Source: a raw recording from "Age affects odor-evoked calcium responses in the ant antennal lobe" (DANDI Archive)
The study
The authors image odour-evoked calcium signals through the antennal lobe of living clonal raider ants (Ooceraea biroi), about two weeks old (nurse-like) or two months old (forager-like), to ask whether odour coding differs with age. Stimuli are five general odorants, two alarm pheromones or paraffin oil solvent.

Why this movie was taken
It is one of many recordings in that collection, not chosen for what it shows. A 61-day-old clonal line B worker (ie1-DsRed, ObirOrco-QF2, 15xQUAS-GCaMP6s) receives 48% ethanol, a general odorant, triggered from 2.4 to 7.4 s. GCaMP6s reports calcium in Orco-positive olfactory sensory axons in the glomeruli. Two-photon, right antennal lobe; up is lateral, right is anterior. Top row: mean of 4 planes 25-70 µm deep; bottom: 4 planes 85-130 µm. Left: fluorescence, contrast set separately per row. Right: dF/F against the first 3 volumes (dark grey no change, brighter a rise, black a fall). 40 volumes, 1.21 s apart, 0 to 47.18 s; 0.385 µm per pixel. Only 8 of 33 planes are used, so some glomeruli are missed. Aligned in x and y only: depth shifts can cause flicker or lobe-wide mottling, and bleaching is uncorrected.

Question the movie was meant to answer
Does calcium in the antennal lobe change when ethanol is given to an older ant, and if so where, when and for how long?

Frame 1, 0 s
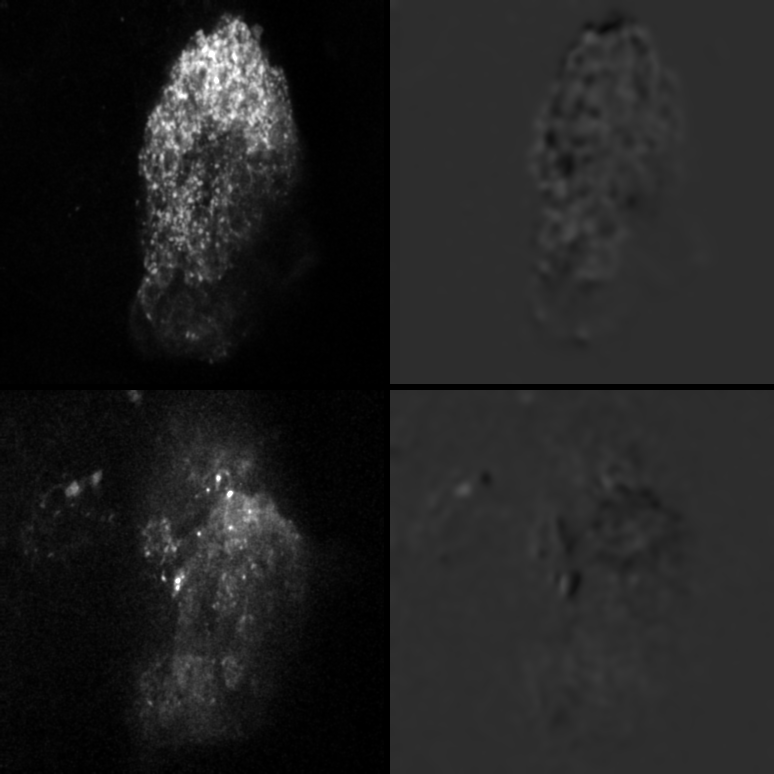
Olfactory sensory neurons in this ant's antenna send axons into the right antennal lobe, where axons carrying the same odorant receptor generally converge on one glomerulus and synapse onto projection neurons and local interneurons. An odorant opens receptor-Orco channels in the antenna, spikes travel down the axons, and calcium enters their terminals. GCaMP6s in those Orco-positive axons therefore reports the sensory input to each glomerulus, not the lobe's output. Ants have hundreds of glomeruli, so ethanol, a general odorant, tests which of these input channels a forager-aged worker recruits.

The lobe is now at rest, 2.4 s before the trigger. In the superficial planes, sensory terminals pack the lobe with granular resting fluorescence, strongest laterally and weaker toward the medial end. Deeper, the axons look sparser, with scattered bright puncta, a small cluster on the posterior side and a faint arc of labelled structures further back. Resting brightness mixes GCaMP6s amount, axon density and basal calcium, so it does not rank activity. No glomerulus-sized rise stands out: dF/F shows only fine mottling and adjacent light-dark pairs at bright deep spots, which fit slight tissue movement better than firing. This volume also belongs to the baseline, so little change is expected.

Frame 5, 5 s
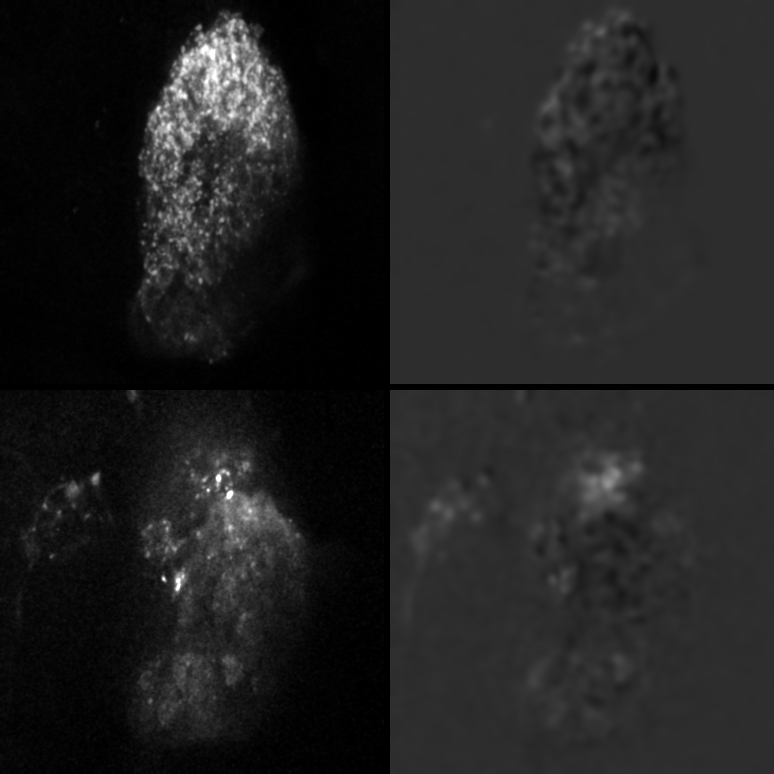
The lateral end of the deep lobe brightens about 2.4 s after the ethanol trigger, either because calcium enters sensory terminals there or because a depth shift carries bright axons into the sampled planes. The compact patch is about 20 µm across and appears within one volume, since only a small dark spot with lighter edges was present at 4 s. The timing suits an odour response, with the lag combining delivery, GCaMP6s kinetics and volume timing. The structure argues for caution: the puncta visible at rest, including a small curved one, brighten, but several new ones also appear around them. In this ant's isopropanol trial the same place brightened already at 2.4 s, too early for odour, and in a repeat ethanol trial it hardly changed at 5 s. A depth shift is therefore at least as likely as firing.

The posterior arc began brightening one volume earlier and is now clearer, but whether it is a second recruited group or displaced tissue is uncertain. Weaker gains medially in the deep lobe are still close to flicker. The superficial glomeruli show no distinct rise yet, and their dark mottling was already present before the trigger, so it does not indicate ethanol-driven inhibition.

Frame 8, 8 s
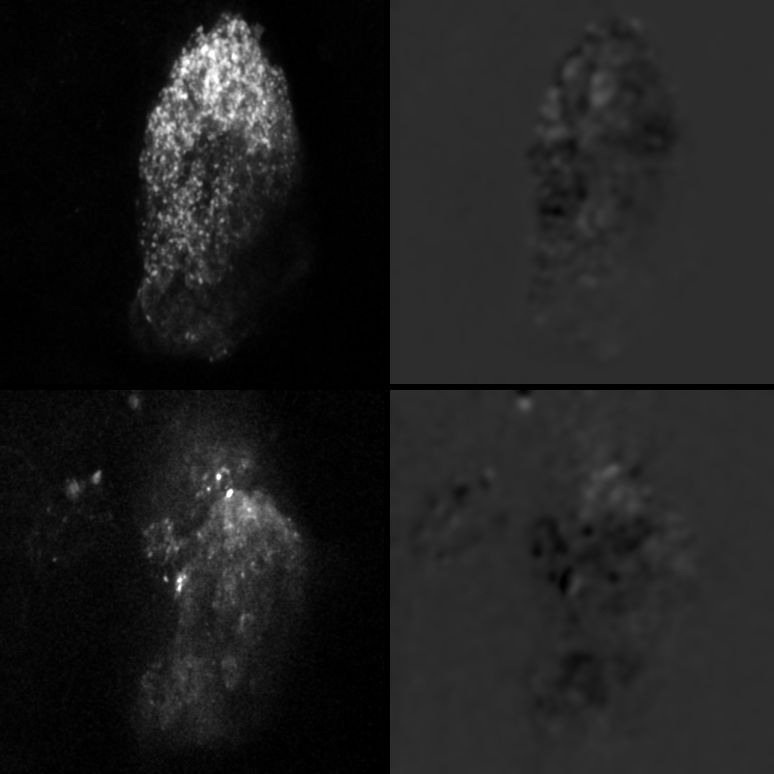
Sensory terminals in the lateral third of the superficial lobe probably take up calcium near the end of the ethanol pulse. A spot roughly one glomerulus wide, about 9 µm, is only a few percent above its pre-odour level at 5-6 s, then about 13% above it at 7 and 8 s, while the lobe as a whole does not brighten and the granules there keep nearly the same arrangement. The same site rose by about 10% at the same time in this ant's repeat ethanol trial, and it lies within a larger response to isopropanol. Calcium entering odour-driven axons explains this better than movement, although the rise is small.

The rise at the lateral end of the deep lobe behaves differently. Its patch stays bright for about two volumes, then falls almost to baseline by 7 s, slightly before the nominal end of the pulse. Sensory axons can adapt, but losing most of the signal within 1.2 s is fast for GCaMP6s, so tissue moving through focus is likely. At 8 s the posterior arc has dimmed below rest, the medial deep lobe has darkened and bright puncta carry paired light and dark edges, which also fit movement. The arc's earlier gain therefore looks more like movement than a second recruited group.

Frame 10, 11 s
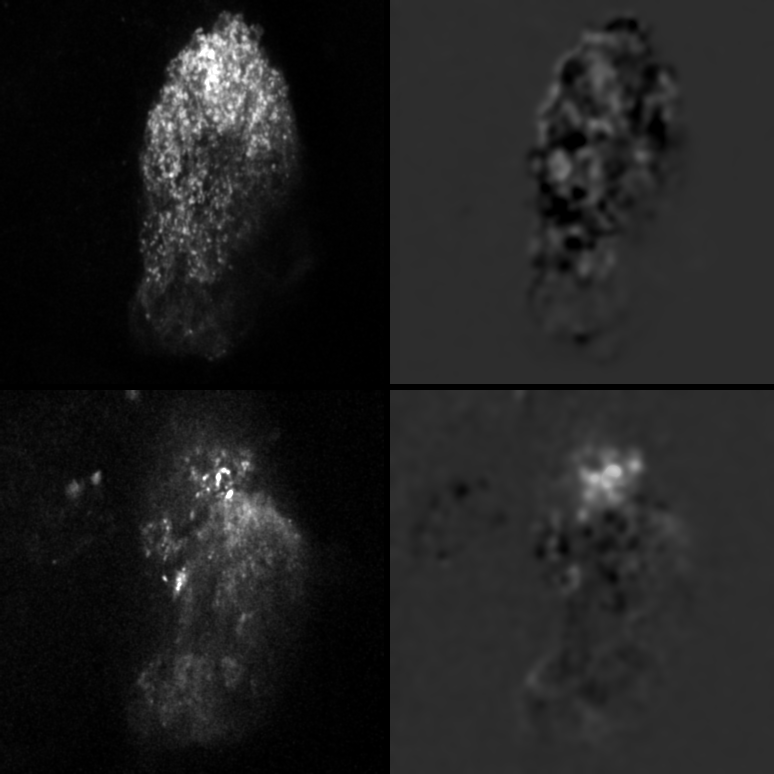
The brain probably shifts in depth, so the lateral end of the deep lobe brightens again, building through 10 s to a strong patch at 11 s, about 3.5 s after the nominal end of the ethanol pulse. Lingering odour or a delayed sensory response could drive calcium back into these terminals. However, while the puncta and the small curved structure present since rest brighten in place, about twice as many puncta are now distinct as at 8 s, as if other axons had entered the sampled planes.

The superficial lobe moves too: between 10 and 11 s its granular terminals rearrange, a ring-like glomerular outline becomes clearer on the posterior side, and dF/F breaks into light and dark patches across much of the lobe. Calcium entry alone would not be expected to redraw so many glomeruli at once. The lateral superficial spot that rose during the pulse is still about 13% above the rest of the lobe at 10 s, before this rearrangement, and about 9% at 11 s, so its calcium may outlast the odour by a few seconds but its decay can no longer be read cleanly. The posterior arc continues to fall below rest, with no sign of renewed recruitment.

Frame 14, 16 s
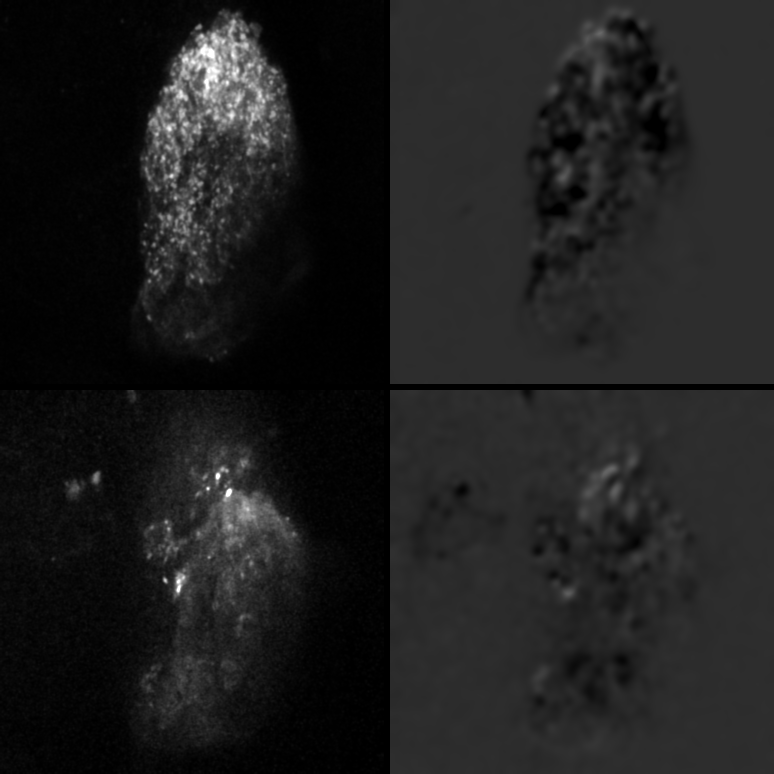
The lateral terminals of the deep lobe stay bright from 11 to 15 s with almost the same internal pattern, then lose most of that gain within one volume at 16 s. A plateau ending in such a sharp step is unlike calcium clearance reported by GCaMP6s, which would normally fade over a second or more.

The tissue itself probably shifts at the same moment. The curved structure among the lateral puncta dims but keeps its shape, while some fainter neighbours are lost, the gain breaks into slanted light and dark streaks, and in the superficial lobe the ring-like glomerular outline weakens while darkening spreads. The brain has probably moved between depths, perhaps through muscle or gut movement, carrying bright axons into and then out of the sampled planes. Medial deep darkening, already growing at 15 s, fits movement plus possible bleaching better than inhibition. The 11-15 s plateau is therefore weak evidence for a prolonged deep ethanol response.

The lateral superficial spot that rose during the pulse has faded more gradually, to only about 5% above the rest of the lobe by 15-16 s. That gentler decline fits calcium clearance better than the deep step does, though movement since 11 s prevents a firm duration.

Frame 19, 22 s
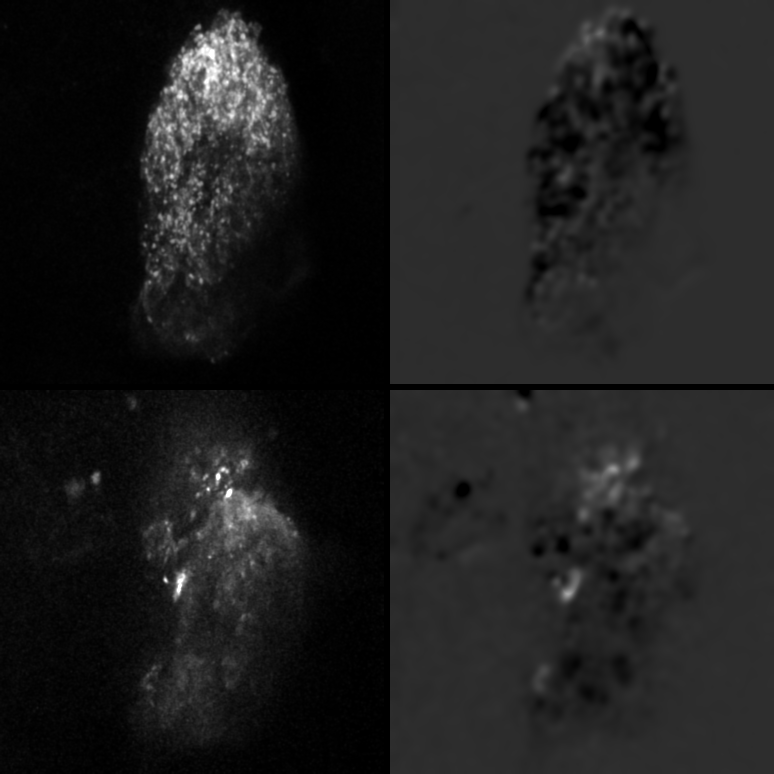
The lateral terminals of the deep lobe brighten a third time, with no known odour pulse to drive them. Their gain is weak at 17 s, rises at 18 s and peaks at 19 s, about 12 s after the pulse nominally ended, then mostly falls by 21 s and partly returns at 22 s. Spontaneous sensory firing or lingering ethanol could contribute, but repeated tissue movement through focus is the simpler explanation, and it further weakens the case that the 5 s rise was specific to ethanol.

Other structures also seem to be displaced. The bright puncta on the posterior side gain a growing light crescent around a dark core, while a punctum in the posterior arc dims and stays below rest, as expected if axons slide partly out of their baseline positions. Darkening of the superficial terminals eases at 17 s, deepens by 21 s and eases again, too erratic for bleaching alone or for steady inhibition. No glomerulus shows a convincing sustained response.

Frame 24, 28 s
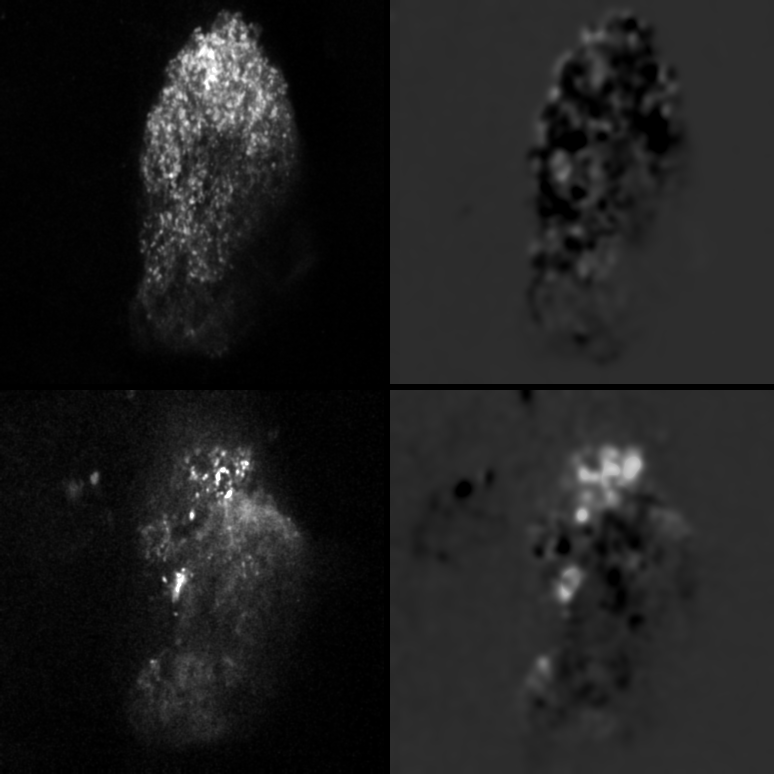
The lateral terminals of the deep lobe lose their remaining gain gradually between 23 and 27 s, then brighten sharply within one volume at 28 s, about 20 s after the pulse nominally ended. A late burst of sensory firing could load these axons with calcium this fast. However, the curved structure that has been present since rest is now joined by many more distinct puncta than at 27 s, and a bright punctum stands out at the patch's posterior-medial edge. Bright axons have probably moved into the sampled planes, so this is weak evidence for a delayed ethanol response.

Neighbouring axons change too: the light crescent at the posterior puncta becomes more ring-like, while dark spots spread through the medial deep lobe. The superficial terminals had already broken into stronger light and dark patches by 27 s, before the deep jump. The brain therefore probably deforms unevenly, rather than shifting as one rigid block, although separate calcium changes in the two layers cannot be excluded.

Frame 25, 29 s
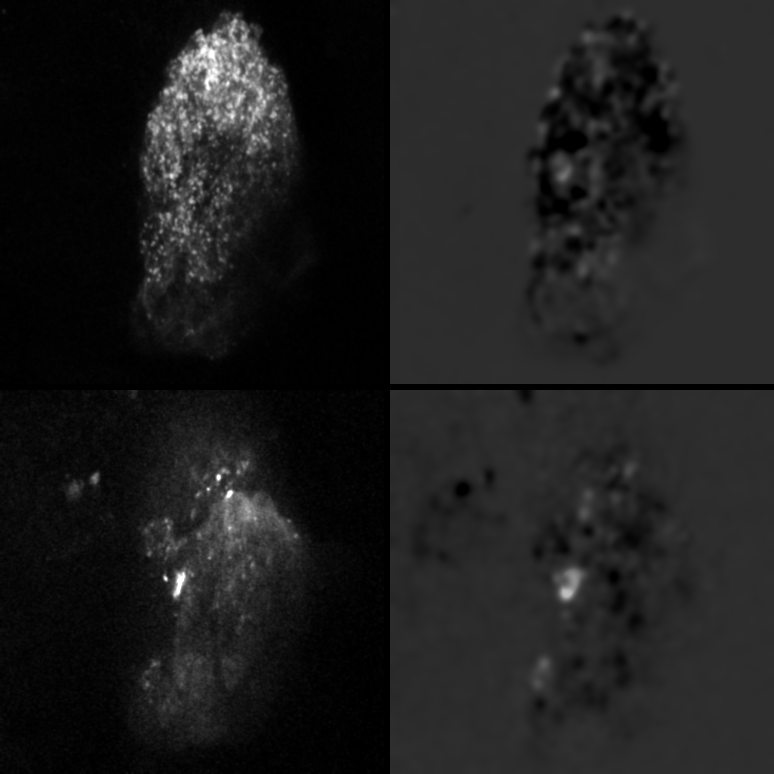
The lateral terminals of the deep lobe lose all of their 28 s gain within one volume, ending slightly below rest, so this brightening lasts barely a second. GCaMP6s usually takes longer to release calcium, and clearance should not carry axons below their resting level. The deep anatomy changes too: most of the extra puncta and the one at the patch's posterior-medial edge fade, while the small curved structure dims but keeps its shape. Sampled tissue has therefore probably shifted in depth again.

The shift is not uniform. The posterior puncta stay bright and their dark core partly fills in, the weaker posterior-medial gain persists, and the superficial terminals keep almost the same mottling. Such a local change leaves room for a brief calcium burst in the lateral axons, because axons dim at rest can become visible when active. Either way, this event about 20 s after the pulse is not clearly tied to ethanol.

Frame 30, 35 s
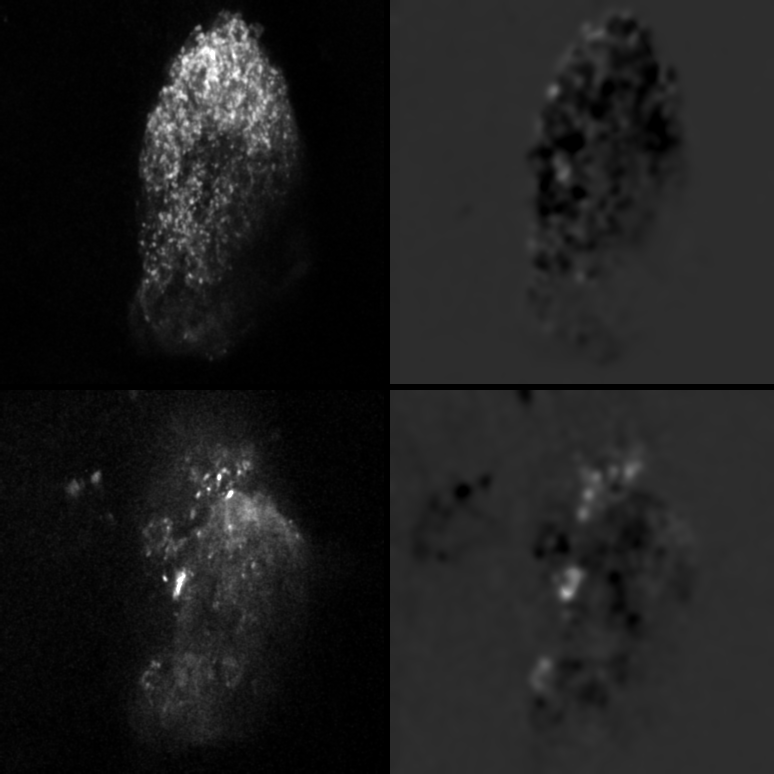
The brain probably keeps shifting in depth, carrying the lateral deep axons partly in and out of the sampled planes. These terminals regain a moderate patch at 30 s, fade unevenly to a minimum at 34 s, then brighten weakly at 35 s, along the same chain of puncta. The small gain at 35 s comes about 28 s after the pulse nominally ended, so it is hard to attribute to ethanol.

The superficial lobe changes over the same seconds: its medial rim outlines itself darkly at 33 s and fades by 35 s, and its mottling eases at 30 and 35 s. A shared disturbance makes a separate lateral calcium burst less likely, although a small one could be hidden. The posterior arc, in contrast, stays dim and in place, so the movement seems to affect the lobe's layers more than the tissue behind it.

The posterior puncta keep their light crescent throughout, only slowly weaker, suggesting a lasting displacement, or slowly raised calcium, rather than repeated firing.

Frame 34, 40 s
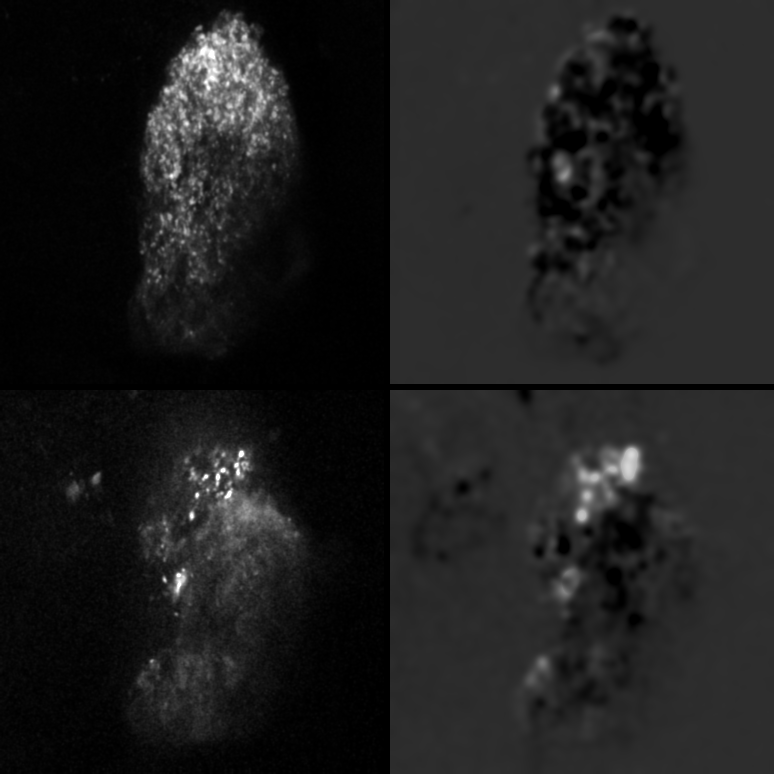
The lateral deep axons keep entering and leaving the sampled planes: their puncta brighten strongly at 36 s, weaken at 38 s, nearly vanish at 39 s and return at 40 s, about 32 s after the pulse nominally ended. At 39 s a dark spot below baseline opens beside the last bright punctum. Calcium clearance should return axons toward rest, so displacement explains this undershoot better.

The medial deep lobe darkens most at 36 and 40 s, just as the lateral axons brighten. In flies, GABA released by local interneurons inhibits sensory terminals presynaptically (PMC4994068), but a shared tissue shift is simpler here.

The superficial terminals darken sharply at 39 s and stay mottled at 40 s, although the deep axons reverse, so the layers probably deform partly independently. The posterior puncta's crescent also weakens by 40 s, so it is not fixed.

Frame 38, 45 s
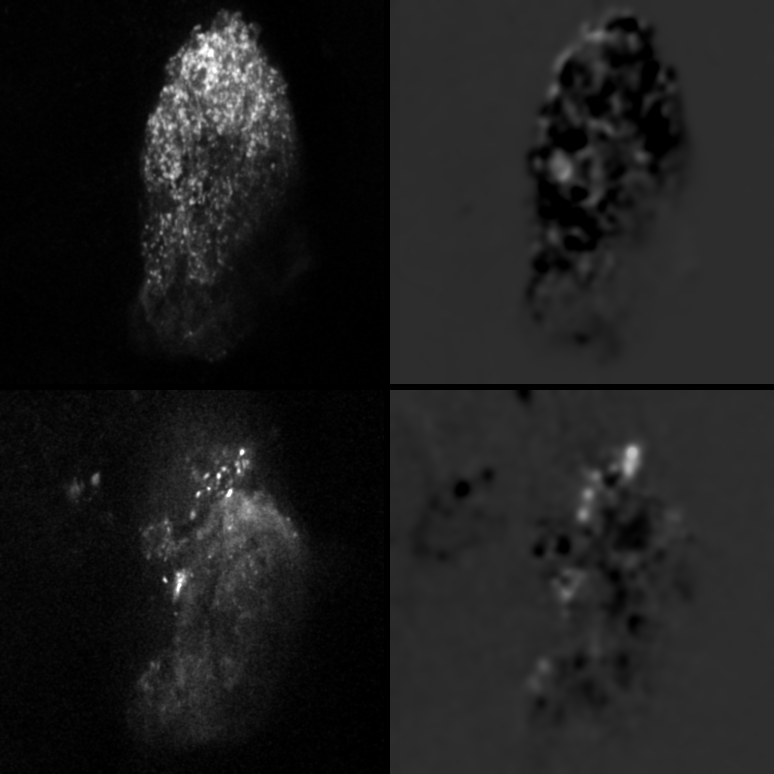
The lateral deep axons go through another partial cycle and never fully leave the sampled planes. Their patch weakens at 41 s, recovers at 42 s, then declines through 44 and 45 s to about a third of its 42 s gain, about 38 s after the pulse nominally ended, when a dark spot reopens between the remaining bright puncta. The medial deep lobe lightens at 41 s and darkens again at 42 s as the lateral axons recover, so opposite changes in neighbouring tissue again favour a shared shift in depth over separate excitation and inhibition.

The most lateral puncta stay above rest throughout, probably because the tissue has settled away from its baseline position, though slowly raised calcium is possible. In the superficial lobe, a glomerulus-sized light patch on the posterior side also persists amid the darkened terminals. It overlies the ring-like outline and has no clear link to the pulse, so displacement again seems likelier than a late ethanol response.

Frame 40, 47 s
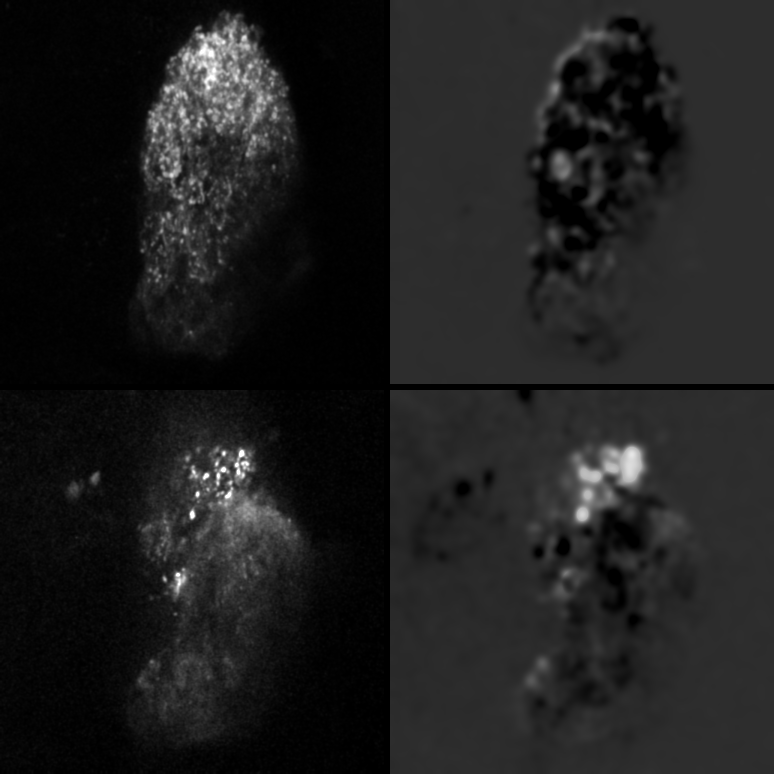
The lateral deep axons barely change at 46 s, when the dark spot among them only partly fills, then brighten strongly within one volume at 47 s, about 40 s after the pulse nominally ended. Many more separate puncta appear in the cluster, while the elongated posterior punctum breaks into smaller ones and the medial deep lobe darkens. A late burst of sensory firing could light these axons, but it would not readily reshape the posterior ones, so another shift in depth is likelier. In the superficial lobe the granules sharpen and the ring-like outline clears again, while its light patch persists.

The recording ends with the lateral deep terminals at about their brightest, long after the odour, so their 5 s rise cannot be separated from movement. The small lateral superficial rise at 7-8 s is the better candidate for ethanol-evoked calcium: it appears once, during and just after the pulse, and this ant's repeat ethanol trial shows it at the same place and time. The lateral superficial terminals were therefore probably weakly recruited for a few seconds. A solvent trial and a calcium-insensitive marker would help decide, and responses in unsampled glomeruli remain possible.

